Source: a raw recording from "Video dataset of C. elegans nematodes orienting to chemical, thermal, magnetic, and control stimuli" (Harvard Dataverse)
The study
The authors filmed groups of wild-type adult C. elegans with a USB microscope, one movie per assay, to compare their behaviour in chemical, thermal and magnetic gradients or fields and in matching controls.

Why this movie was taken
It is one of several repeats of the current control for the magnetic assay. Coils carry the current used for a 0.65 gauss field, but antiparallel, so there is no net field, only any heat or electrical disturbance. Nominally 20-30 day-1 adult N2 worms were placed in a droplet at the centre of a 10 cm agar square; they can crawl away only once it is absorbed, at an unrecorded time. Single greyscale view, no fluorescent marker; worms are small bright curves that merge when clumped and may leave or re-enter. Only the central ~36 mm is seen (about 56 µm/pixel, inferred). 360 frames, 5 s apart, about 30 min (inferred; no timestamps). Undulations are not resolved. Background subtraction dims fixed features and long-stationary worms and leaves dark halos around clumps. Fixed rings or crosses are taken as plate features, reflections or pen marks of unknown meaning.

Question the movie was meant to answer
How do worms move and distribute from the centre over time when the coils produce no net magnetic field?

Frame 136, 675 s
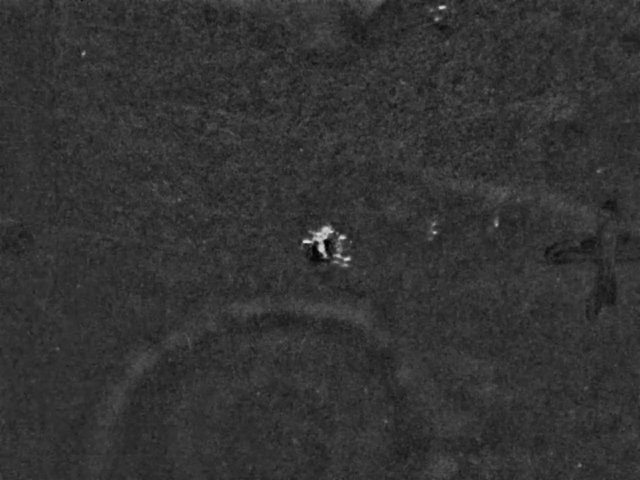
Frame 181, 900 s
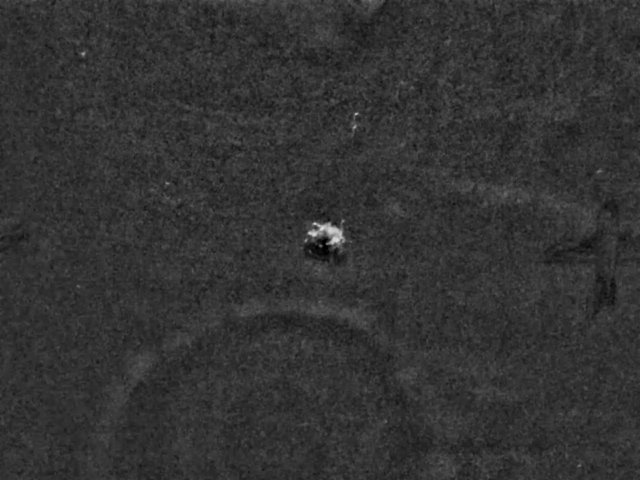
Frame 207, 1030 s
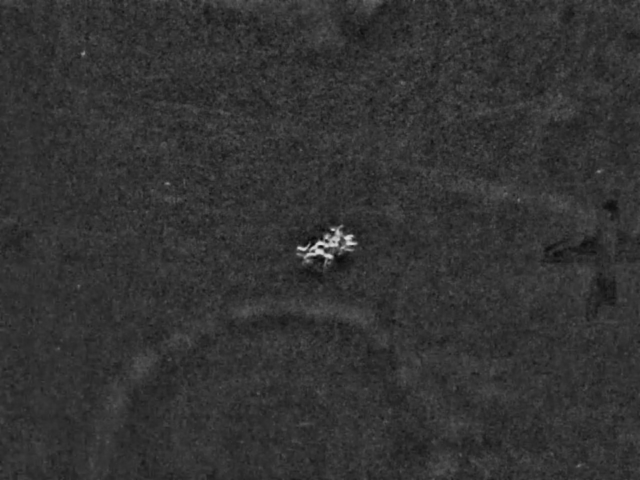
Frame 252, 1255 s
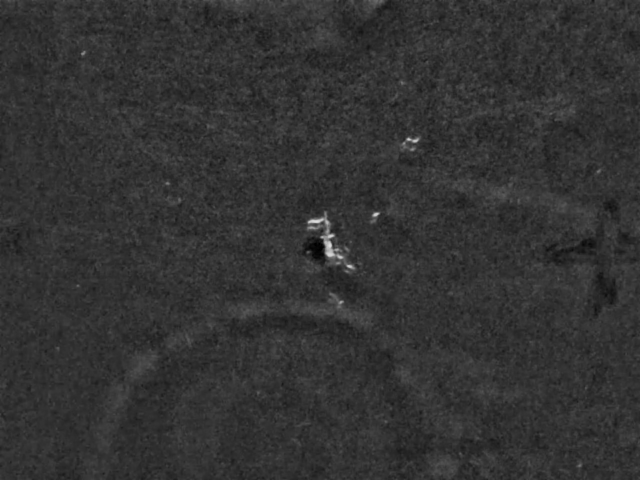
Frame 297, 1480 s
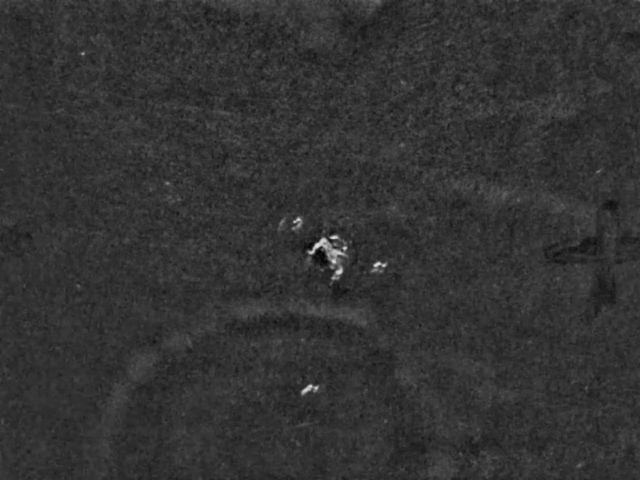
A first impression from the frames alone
Early leavers probably all came back to a clump only 2-3 mm wide, leaving no free worm in view for about 3 minutes. Seen: three worms roamed the plate for over 10 minutes. Between about 755 and 1030 s they were lost one by one at the clump, and no free worm was visible from about 1035 to 1220 s. Established: N2 adults are usually solitary foragers, and turn-rich local search after food loss can bring a worm back over its own area. Inference: a target this small is easy for an undirected crawler to miss, so repeated capture hints at something that raises arrival or retention. Candidates are residual food or ascaroside cues, moisture sensing, or a wet film that traps any worm touching it. Identity gaps and fading worms weaken the claim.

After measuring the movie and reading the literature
Three stray worms crawled back into the clump
Three of three free worms in view at the start of one movie were followed back into the central clump within about 200 seconds of one another, but across six movies worms near a clump reached it in 18 of 36 resolved approaches, close to the 15.8 expected from undirected crawling.

The causal test comes first: telling attraction from chance needs worms beside an empty droplet, a conditioned droplet and a live clump, and no movie here offers that. The test that could be run, comparison with random walks across movies, came out against a general homing cue.

What is seen is real, in one movie. At the start of CC2 three worms are already free, 7.6 to 16 mm from a compact clump. They wander with frequent turns for over twelve minutes. Two pass out of view at the right and worms re-enter there, so they may not be the same animals, and none is seen to leave the clump first. Three of three then reach it: at frame 153 (760 s), 163-164 (815 s) and 192-193 (960 s). One more excursion ends at frame 207. From frame 206 to 245, about 200 s, no worm is in view beyond 3 mm. Background subtraction, drift and edge loss do not explain the arrivals, but the cropped view hides distant worms.

Taken alone, CC2 looks unusual. Walks built from its own steps give all three arrivals by frame 207 with a probability of 0.001 to 0.017, and every resolved crossing before frame 207 ended at the clump, 3 of 3 in each direction. But this movie was chosen for the event, and comparable inward bouts occur at frames 31-40, 71-80 and 271-280. Across six movies, inward crossers at 5.6 mm reached the clump in 18 of 36 resolved cases (15.8 expected), and outward crossers at 4.5 mm came back in 23 of 64 (21.3 expected); 42 crossings were unresolved. Outside tracks in the other five movies hit 3 of 16 (2.6 expected), or 2 of 14 (1.6) without two that began beside the clump. Two of five movies hold a clear single long-distance arrival; none repeats the 3-of-3 event. These counts are too small to exclude a modest bias.

The empty window is ordinary: such windows occur in five of six movies and last longer in CC8 (335 s) and NF3 (305 s). The clump loosens after frame 136, as if a droplet were being absorbed, but no film is visible.

The nearest known result that I opened is local search by N2 after food removal (PMC4358340). N2 attraction to indole ascarosides and film adhesion are known possible causes, untested here. The preprint could not be found and was not read. What is left as new is a description of one event. I judge undirected local search with clump retention most likely, about 60%, with plate-specific attraction still open.

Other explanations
1. Attraction to the clump over several mm (residual bacteria, indole ascarosides, CO2, moisture), about 20%. For: 3 of 3 arrivals in CC2 and the low CC2-only walk probabilities; N2 hermaphrodites are attracted to icas#3 (PMC3254649, opened). Against: 18 of 36 versus 15.8 in six movies; NF3 alone 1 of 5 resolved; worms in CC8 and CC13 came to 75-118 px and turned away. A modest or plate-specific cue is not excluded.
2. Retention only (film or adhesion holding whatever touches the clump), as a cause of the empty window about 60%, overlapping with the favoured explanation. For: compact clump before f136; empty windows in 5 of 6 movies; liquid-film adhesion is raised in PMC6522220 (opened). Against: a worm left at f188-198; outward return rates (23 of 64) match the walk; no film is visible. How long a joiner stays is not measurable because identities merge.
3. Shared disturbance near f146-154 (coil, vibration, light), about 5%. For: arrivals close in time. Against: no brightness change or shift at sampled frames; coil timing unknown. No formal synchrony test was made.
4. Fading, edge loss or identity error mistaken for arrival, under 5% for the three arrivals; exchange with unseen worms at f11-60 is a real possibility and affects 'return', not arrival.

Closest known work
Nearest: PMC4358340 (opened): N2 local search with many sharp turns for about 15 min keeps a worm near its start, then global search. Same: turn-rich wandering near the origin. Differs: no clump to enter. Left as new: only the description of three N2 adults entering a clump in one control movie.
PMC7202895 (opened): thousands of N2 dried down in a droplet then spread; aggregation tied to bacteria. Differs: density; no return to the droplet in passages read.
PMC6522220 (opened): 40 N2 on food disperse after initial transient aggregation; film adhesion mentioned. Differs: on food.
PMC3254649 (opened): N2 hermaphrodites attracted to indole ascarosides. Differs: applied compound.
PMC3818405 (opened): off-food N2 can keep direction for tens of minutes, not captured by simple isotropic walks; so my null is imperfect.
PMC8354456 (not opened): starved L1 aggregation model. Differs: larvae.

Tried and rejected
Edge exit or fading for the three arrivals: rejected by frame-by-frame positions. Drift, flicker, repeated frames: none found.
Could processing have made it? Background subtraction dims only worms that stay put for nearly the whole movie, and these were moving until they met the clump, so it is an unlikely cause of the arrivals. It could hide a motionless worm in the empty window. The detector also drops recurrent positions. The cropped view hides worms outside 36 mm, and choosing this excerpt makes the event look rarer than it is.
A general arrival bias was not found. The crossing measure recovers viewed arrivals (CC8 f35-38, NF3 f54-57, CC2 f150-153 and f156-163) but leaves the third CC2 worm (crossing at f170) unresolved because its track broke, so it undercounts.
Not done: synchrony permutation (identities mix at f80-130), joiner dwell time, field-on movies. NF6 centre was approximate by eye after the automatic one fell on a plate feature, and NF6 seems to change view near f58. Literature searches on capillary clustering found nothing relevant; the hygrosensation search was refused.

